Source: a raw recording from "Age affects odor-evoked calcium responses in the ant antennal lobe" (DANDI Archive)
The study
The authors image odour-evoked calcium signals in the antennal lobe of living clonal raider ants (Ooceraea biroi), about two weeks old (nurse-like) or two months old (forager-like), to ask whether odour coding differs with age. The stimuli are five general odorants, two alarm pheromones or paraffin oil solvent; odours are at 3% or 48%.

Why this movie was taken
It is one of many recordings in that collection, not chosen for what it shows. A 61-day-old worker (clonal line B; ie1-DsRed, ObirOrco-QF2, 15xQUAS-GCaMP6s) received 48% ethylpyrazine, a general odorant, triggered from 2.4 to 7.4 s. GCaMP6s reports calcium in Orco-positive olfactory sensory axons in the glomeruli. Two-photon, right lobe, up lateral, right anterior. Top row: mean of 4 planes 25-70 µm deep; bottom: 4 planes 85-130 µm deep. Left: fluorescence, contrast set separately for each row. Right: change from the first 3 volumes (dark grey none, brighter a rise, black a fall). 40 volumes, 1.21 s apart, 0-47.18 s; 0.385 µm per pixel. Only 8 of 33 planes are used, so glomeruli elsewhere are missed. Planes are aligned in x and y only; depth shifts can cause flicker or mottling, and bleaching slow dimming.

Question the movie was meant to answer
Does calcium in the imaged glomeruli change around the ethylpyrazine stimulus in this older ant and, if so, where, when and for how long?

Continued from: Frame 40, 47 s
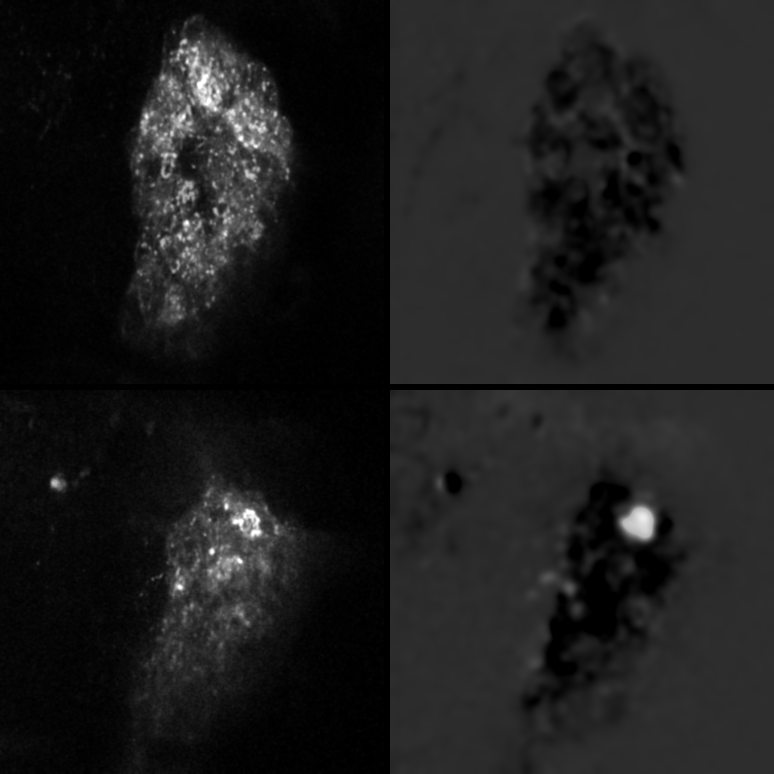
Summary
Olfactory sensory axons carry odour signals from the antenna into antennal lobe glomeruli, and calcium entering their terminals brightens GCaMP6s. Before the trigger at 2.4 s, the imaged axons showed no recognisable response, only mottling best explained by brain movement. In the deeper planes, one lateral-anterior glomerulus, about 12 µm across, rose faintly at 6 s (15%) and clearly at 7 s (45%), passed half its final size at about 8 s and reached a plateau near 150% by 16 s. From 8 s its axon terminals formed a bright ring around a dim core. They held that level to about 30 s, then eased to about 123% at 47 s, nearly 40 s after the trigger ended. The unresponsive deep neuropil dimmed in proportion, so the easing looks more like bleaching or drift than recovery. This outlasts ordinary sensor decay, so the axons were probably still being driven. Shallow glomeruli showed no convincing odour response. The deep neuropil around the active glomerulus darkened patchily, through some mixture of movement, bleaching and perhaps inhibition that this movie cannot separate.

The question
Yes, calcium changes around the stimulus, and the movie answers this partly. Where and when are clear: one deep lateral-anterior glomerulus rises from about 6 to 7 s (absent at 0 s, present at 7 s, strong at 23, 35 and 47 s). Its smooth growth in one place while other tissue jitters argues against motion. Duration is only a minimum, about 40 s, because the return to rest was not recorded. A weak anterior neighbour at 7 s only flickered. A ring-shaped glomerulus medial to the active one rose by about 15% at 8 to 10 s, but in step with tissue movement, so it is an uncertain second candidate. Other recordings support ethylpyrazine as the cause. A second trial in this ant raises calcium at nearly the same place from 7 s, and in two other older ants deep glomeruli also rise at 6 to 10 s and stay high to 47 s, some in more than one place. Alarm pheromone given to this same ant produced no rise there, although that patch was already about twice as bright at the start, which weakens it as a control. No solvent trial was compared. Glomeruli in omitted planes, weak responses and inhibition remain unresolved.

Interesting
First, the active glomerulus shows almost no decay beyond the general dimming. Its axons may face lingering ethylpyrazine or carry slowly deactivating receptors. The persistence is clear, the cause unknown. Responses can fade under the same recording conditions: in another older ant, 3-hexanone responses largely decayed by 47 s, so persistence may depend on the odour or receptor. In this ant's alarm pheromone trial the same patch started bright and slowly faded, which could be activity left from an earlier stimulus or a slightly different depth. Measuring vapour with a photoionisation detector, flushing with clean air and recording for longer at 3% and 48% would help.

Second, GCaMP6s forms a ring around a dim core, from 8 s onward. Sensory terminals may occupy the rim, as in honeybees [PMC4148592], with projection neuron dendrites inside. I am confident of the ring, moderately of this reading. Single-plane stacks with separately labelled sensory axons and projection neurons would test it.

Third, small bright points and a thin process at the posterior edge of the deep neuropil appear abruptly between 22 and 23 s and stay visible at 35 and 47 s. They could be axons feeding an active glomerulus, but they come some 15 s after the response began, and similar points are visible from the start of the alarm pheromone trial, so a shift in depth is more likely. Repeated odour and solvent trials with depth correction, plus tracing of the process, would decide.

